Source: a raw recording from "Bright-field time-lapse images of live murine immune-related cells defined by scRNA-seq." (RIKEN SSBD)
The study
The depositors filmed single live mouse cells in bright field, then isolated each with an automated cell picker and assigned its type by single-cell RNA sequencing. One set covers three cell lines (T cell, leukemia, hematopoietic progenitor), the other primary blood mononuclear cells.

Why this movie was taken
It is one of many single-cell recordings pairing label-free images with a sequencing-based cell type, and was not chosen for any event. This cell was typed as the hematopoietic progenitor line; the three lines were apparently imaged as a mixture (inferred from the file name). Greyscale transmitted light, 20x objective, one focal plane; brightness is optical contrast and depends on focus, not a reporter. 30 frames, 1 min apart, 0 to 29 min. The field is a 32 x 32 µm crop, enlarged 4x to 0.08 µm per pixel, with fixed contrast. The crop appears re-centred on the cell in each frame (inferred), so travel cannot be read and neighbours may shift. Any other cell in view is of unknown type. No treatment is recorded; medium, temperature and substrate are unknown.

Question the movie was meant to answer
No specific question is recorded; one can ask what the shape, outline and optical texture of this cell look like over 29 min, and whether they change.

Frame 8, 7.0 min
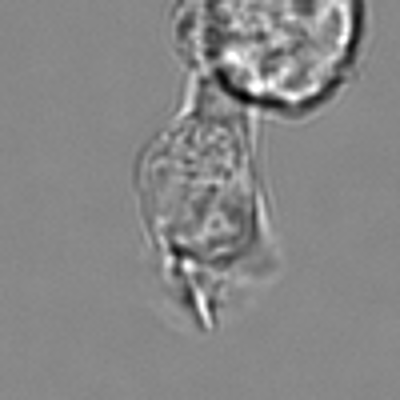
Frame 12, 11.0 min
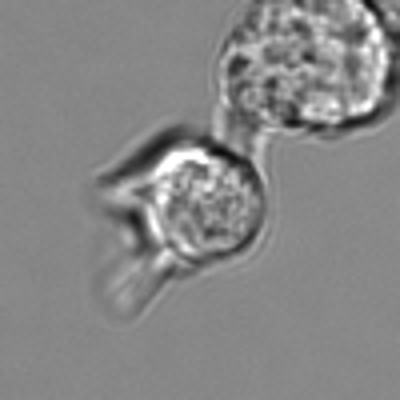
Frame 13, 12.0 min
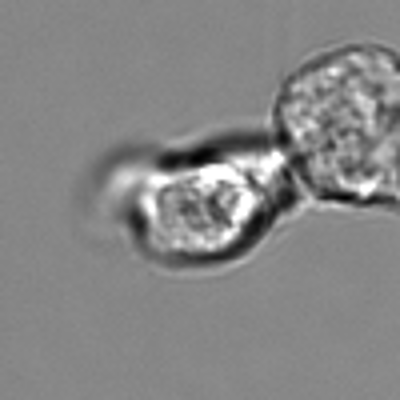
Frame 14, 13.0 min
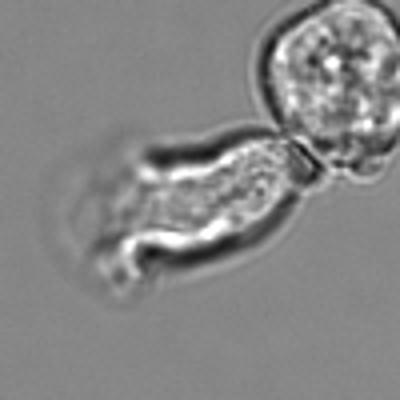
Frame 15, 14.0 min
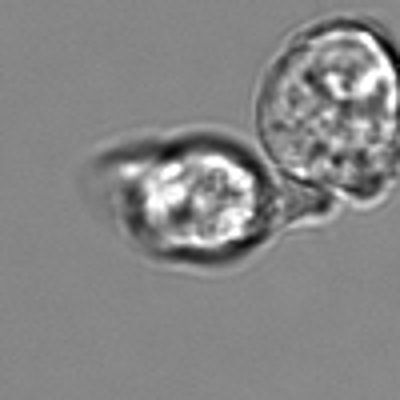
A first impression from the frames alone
The two attached cells see-saw: one tends to be thick and refractile while the other is thin. Seen: at 6, 7 and 9 min the round cell has a thick dark/bright rim while the crawler is flat and weakly contrasted. At 11-12 and 19 min this reverses, with a thick crawler and a thin-edged round cell. At 24 min the crawler's free half is thick beside a thin-edged round cell, and at 25-29 min the round cell thickens while the crawler stays thin. The relation is not strict: both look thin at 16-18 min and both fairly thick at 21 min. The notes use single reversals to reject a focus shift but never treat the alternation as a pattern. Inference: the cells may be mechanically coupled through the contact, so that one spreading lets the other lift or tighten. If they are sisters with an open bridge, cytoplasm could be exchanged. Independent cycles that happen to alternate remain a serious alternative, because the number of reversals is small.

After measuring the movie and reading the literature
No see-saw shown between two touching cells
Two touching blood cells each switch between looking thick and thin over half an hour, but across all 30 frames they are opposite in only 16 and alike in 14, so a see-saw is not shown, although a weak or delayed link cannot be ruled out.

First, what could not be tested. Cell height, volume and cytoplasm exchange cannot be read from one bright-field plane, and only two touching pairs could be scored. The claims below concern rim contrast in those pairs.

Two blood-lineage cells, one round and one crawling, stay in contact for most of 29 min. The first reader saw one look thick while the other looked flat and proposed a see-saw. The swings are real: the dark rim ranged from 39 to 123 grey levels in the round cell and 42 to 115 in the crawler. Most named frames do show opposite states, clearest at 6-9, 19 and 24, and 26-29 min.

As a rule across the movie, it is not shown. Sixteen of 30 frames are opposite and 14 alike (p = 0.51). Zero-lag correlation is -0.11 over all frames and -0.21 from frame 5, and no rim measure is significant against surrogates with the same slow dynamics. Choosing frames can make such a pattern: the named frames give -0.75 and the rest +0.43, and choosing the most opposite frames from surrogates gives a similar split. Cropping does not explain the lack of correlation: allowing for visible rim length leaves -0.12. The test finds r = -0.6 in 80-96% of trials but r = -0.4 only about half the time.

Several results point the other way. The round cell's rim is anticorrelated with the crawler's three minutes earlier (r = -0.71 from frame 5, lag-corrected p = 0.012), in both long crop epochs (-0.65, -0.72), though less so after detrending. In the second pair, 20 of 30 frames are opposite (p = 0.04) and core texture gives -0.40, but its rim correlation is not significant and the lag is absent. Pooling both pairs gives one of eight tests below 0.05. Only one of four mainly single-cell movies swings as strongly as this pair, although line and focus differ there.

A common focus shift is a poor explanation, because the two edges change differently between 19 and 29 min. An open bridge is unlikely: at 2 min a background-level gap of about 0.8 um separates the round cell from the crawler's bleb, though a thin or out-of-plane strand is possible.

The record is silent and no paper was found. The nearest work opened, hydraulic competition in bridged germ cells, rests on connections not seen here. Largely independent motility cycles remain the best explanation, at about 70%; a weak or delayed coupling is a lead from one of two pairs.

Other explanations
1) Mechanical coupling through the contact, weak or delayed by about 3 min: about 0.18. For: lag -3 r = -0.71, present in both long crop epochs; mostly negative signs; second pair 20 of 30 opposite. Against: no zero-lag effect in the main pair; lag effect absent in the second pair in both directions; the lag was found among seven.
2) Common focus or tilt as main cause: about 0.09. For: at 0-1 min both cells are bright-edged, so focus may vary between frames; no focus reference. Against: the two edges change differently between 19 and 29 min.
3) Cytoplasm exchange through an open sister bridge: about 0.03. Against: at 2.0 min a line from the round cell to the crawler's terminal bleb is at background over about 0.8 um (7.5-8.3 um; image), so no connection is visible in focus; contact is back at 3 min. A thin or out-of-plane strand is not excluded. Sisterhood unknown. Round-cell outline area in frames 18-30 (152-174 um2) does not follow the crawler's rim (r = -0.12). In the second pair, areas are anticorrelated in frames 1-17 (r = -0.67, circular p = 0.06) but not over all frames (-0.05), and area does not track the rim of the same cell.

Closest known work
Nearest opened: PMC8548275 (passages): C. elegans germ cells joined by bridges show a hydraulic, two-balloon-like instability, some growing while others shrink. Same: connected cells changing in opposite senses. Differs: open bridges, volumes analysed, lasting growth or shrinkage rather than repeated alternation. Left as new here: nothing established, only an unreplicated 3 min lag in one pair.
PMC9730121 (opened, passages): daughter cells pull on their bridge with nN forces. Same: force between attached cells. Differs: the passages read describe no alternation; our cells are not known to be sisters.
PMC2864235 (opened, passages): single amoeboid cells cycle between protrusion and retraction. Same: cycling cells. Differs: no thickness or touching-pair analysis in the passages read.
PMC4807848 (opened, passages): spread cells round up in about 30-60 s. Same: fast enough to fall between our frames. Differs: chemically detached cells.
PMC4328143: abstract seen in a check only, not opened; contractility fluctuations switch single-cell motility.
Shape oscillation between daughters in cytokinesis is a remembered lead that searches 11, 18 and 27 did not return; untested.

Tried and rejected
Segmentations in checks (failed) and 16 mis-split the main pair; replaced by a check. Signed inner-minus-outer score rejected as sensitive to outline position.
CROPPING: the crop follows the round cell (frames 1-3), then the crawler (4-17), then the round cell again (18-30), so one cell is often cut. Could this produce or hide the pattern? Rim darkness does not track visible rim length (r = -0.09 and 0.02); removing it gives r = -0.12; the 20 frames with long rims in both give -0.13; epochs 4-17 and 18-30 give -0.08 and -0.32. So truncation does not explain the null, though pair volume is unmeasurable. Frames 1-3 give r = 0.98, too few to use.
PROJECTION AND AVERAGING: single plane, no frames averaged. Refractility is one-plane optical contrast, so height and focus are confounded. The 4x enlargement applies equally to both cells. One-minute sampling could miss faster alternation.
EXCERPTING: choosing frames can create the pattern (surrogates).

